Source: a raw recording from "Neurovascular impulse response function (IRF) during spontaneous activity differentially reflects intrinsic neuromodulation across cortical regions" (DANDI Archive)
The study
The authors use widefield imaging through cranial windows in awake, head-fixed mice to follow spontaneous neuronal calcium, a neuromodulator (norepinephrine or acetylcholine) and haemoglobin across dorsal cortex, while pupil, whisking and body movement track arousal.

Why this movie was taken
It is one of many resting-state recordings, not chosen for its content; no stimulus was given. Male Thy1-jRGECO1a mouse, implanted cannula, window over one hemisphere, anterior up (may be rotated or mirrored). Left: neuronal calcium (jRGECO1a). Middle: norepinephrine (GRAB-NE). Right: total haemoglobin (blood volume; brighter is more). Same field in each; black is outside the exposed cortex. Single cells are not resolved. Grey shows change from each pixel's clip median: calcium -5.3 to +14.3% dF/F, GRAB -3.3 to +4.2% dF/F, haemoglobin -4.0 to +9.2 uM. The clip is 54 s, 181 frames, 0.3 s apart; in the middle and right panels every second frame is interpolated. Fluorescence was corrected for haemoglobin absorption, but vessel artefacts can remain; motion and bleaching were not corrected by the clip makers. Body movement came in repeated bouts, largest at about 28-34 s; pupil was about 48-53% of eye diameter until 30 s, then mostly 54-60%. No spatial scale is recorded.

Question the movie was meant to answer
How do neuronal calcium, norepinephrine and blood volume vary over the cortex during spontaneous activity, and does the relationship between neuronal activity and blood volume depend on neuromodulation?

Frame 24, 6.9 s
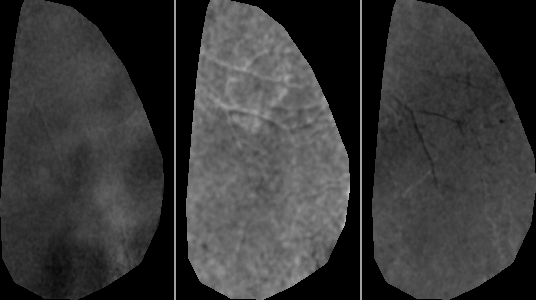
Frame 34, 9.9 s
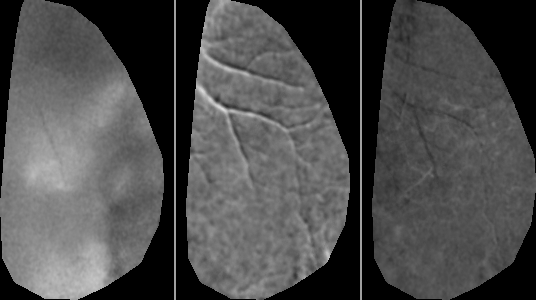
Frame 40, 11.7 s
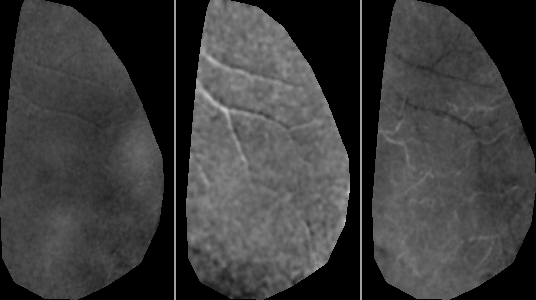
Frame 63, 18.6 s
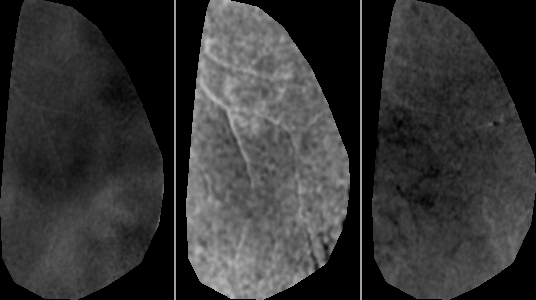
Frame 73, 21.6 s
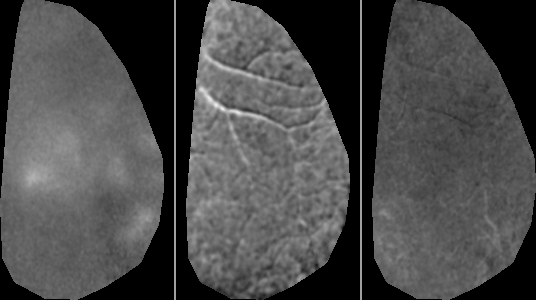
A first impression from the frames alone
One arteriole segment fills first and undershoots first. Seen: this segment stands out as filled when little of the network does (6.9, 9.9 and 29.4 s). It is bright again when the whole network is full. After dilation it is darker than its surroundings while nearby tissue and the central trunk are still raised (36.6, 36.9 and 47.7 s). A small bright dot remains near its medial end at 36.6, 36.9, 41.4 and 41.7 s, perhaps where a vessel dives or joins. The segment lies close to the medial site where neurons flare at 9.9 s and where the 28.8 s surge is strong. Inference: it may be a lead or unusually reactive segment that starts dilation for the network and then constricts below its resting state. An undershoot in an arteriole while veins remain full separates active constriction from passive drainage.

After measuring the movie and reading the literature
Early-filling arteriole depends on background subtraction
One small arteriole stands out from its surroundings slightly early in the main movie (before the typical arteriole in 9 of 9 events but first in none), yet the lead vanishes when surrounding tissue is not subtracted, repeats in only 10 of 17 events of a second movie, and its 'undershoot' is an ordinary trough seen against blood-filled tissue.

A net of winding arterioles in this mouse's cortex brightens every few seconds, while straighter veins brighten later and longer. The reader picked one short arteriole and proposed that it fills first, then constricts below rest.

Two tests speak against this. First, the lead depends on how much surrounding tissue is removed. Without subtraction the segment ranks 19th of 27 arteriole pieces (+0.02 s); with full subtraction it ranks 2nd (-0.21 s); with slight over-subtraction its lead grows to an implausible 1.56 s. The other two movies slide the same way. Second, it was first in 0 of 10 events, or 0 of 9 with another threshold.

Something does remain. The line is real and stands out by 0.9 uM at 6.6 s and 0.6 uM at 29.4 s, well above random lines. Its contrast reached half-rise before the median piece in 9 of 9 main events. But in a second resting movie of the same animal this happened in 10 of 17 events and the reverse in 6, although its overall lag again ranked 2nd. Under noradrenergic blockade only two events could be timed and motion was strong. Early emptying was not consistent in the main movie: 5 of 10 or 6 of 9.

The undershoot fails as stated. Contrast with close flanks bottomed at -0.77 uM before the surge and -0.75 after it. At 36.6 s, when the segment looks dark, its own blood volume was +0.74 uM against earlier lows near -3.5 to -3.9. The surrounding tissue was still full. A wider ring does give a deeper contrast at 51-53 s, and the segment ranks low among pieces after the surge, but the resting replicate shows no special undershoot.

Processing could have produced much of the impression. Every second frame is interpolated, each pixel's median is removed, and true samples are 0.6 s apart, so lags of 0.1-0.2 s are estimates between samples. Edge asymmetry equals or exceeds the signal at two cited frames.

A real tendency of central branches to precede feeding trunks is possible: lag falls with edge distance in 2 of 3 movies but not in the resting replicate. Pre-event calcium beside the segment was in the top five pieces in only 2 of 10 events. Diameter, flow direction and propagation were not measured. Retrograde dilation in awake mice is already published (PMC7481125). The dataset's record says nothing of single vessels, and its paper was not found. What is left is a weak lead in one animal, most simply read as a contrast effect.

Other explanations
1. A real small lead shared by central branches, with feeding trunks later (about 25%). For: lag falls with distance from the window edge in the main movie (rho -0.62; -0.45 high-passed and without pieces 34 and 36) and under blockade (-0.79 raw); pieces 43, 20 and 40 are also early. Against: no gradient in the resting replicate (rho -0.06, p 0.77), so 2 of 3 movies, one with heavy motion; neighbouring pieces are not independent; lag order between movies agrees weakly (rho 0.25 and 0.34, not significant).

2. Brain displacement or overlap with the trunk vein (about 12%). For: contrast correlates with edge asymmetry of the anterior vein (-0.44), trunk (-0.32) and itself (+0.29), and with trunk contrast (+0.40); at frames 33 and 161 asymmetry (0.55, -0.80) exceeds contrast. Regressing non-arterial components left 9 of 27 pieces usable, segment r 0.33 and rank 7: the test failed to support the lead, though it also removes vascular signal. Against: asymmetry only 0.03 at frame 37 and 0.11 at 99; the medial half, away from the vein, leads more.

3. Earlier or stronger local neurons (about 8%). For: calcium beside it exceeded the map mean at frames 33 (4.1 against 1.9%) and 99 (12.2 against 6.2%). Against: pre-event calcium ranked in the top 5 of 27 in only 2 of 10 events; local calcium lag -0.02 s.

4. A lead segment that starts dilation for the network (about 5%). Against: first in 0 of 10 main events and 2 of 17 in the replicate. Propagation was not tested.

5. Active constriction below rest (under 5%). For: wide-ring contrast at 51-53 s. Against: close-flank and absolute minima are no lower after the surge; resting diameter is unknown.

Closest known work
Nearest: PMC7481125 (opened at passages). Same: awake mouse pial arteries seen in HbT, with arteriole before upstream artery (HbT about 1.6 mm/s, diameter 1.15 mm/s). Differs: whisker stimulus, measured diameter, propagation speed. Left as new here: at most a repeated early rank of one segment at rest, which the data do not establish.

PMC8270975 (opened at passages): onset times vary widely between cortical vascular arbors. Differs: two-photon, stimulated.

PMC12361817 (opened at passages): resting awake vasomotion is patchy, arterial activity about 0.33 s before veins. Differs: laser speckle, no segment ranking.

PMC7556878 (not opened; abstract only): locomotion dilates arteries in awake mice.

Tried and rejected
Unsubtracted HbT: no lead in 3 of 3 movies. Ring distance: rank 2 for both alternative rings in both resting movies; rank 2 or 9 under blockade. A ring test labelled (0,4,8) is invalid: zero dilation in that routine floods the mask, so I ignore it. Early emptying: not consistent, 5 of 10 or 6 of 9 events; 12 of 17 in the replicate. Vessel width: rho 0.00 with lag; amplitude: rho 0.51, a confound. Slow tail after the surge: main rank stays 2 after high-pass. Calcium saturation: none at frames 97-99. Motion/vein regression: inconclusive.

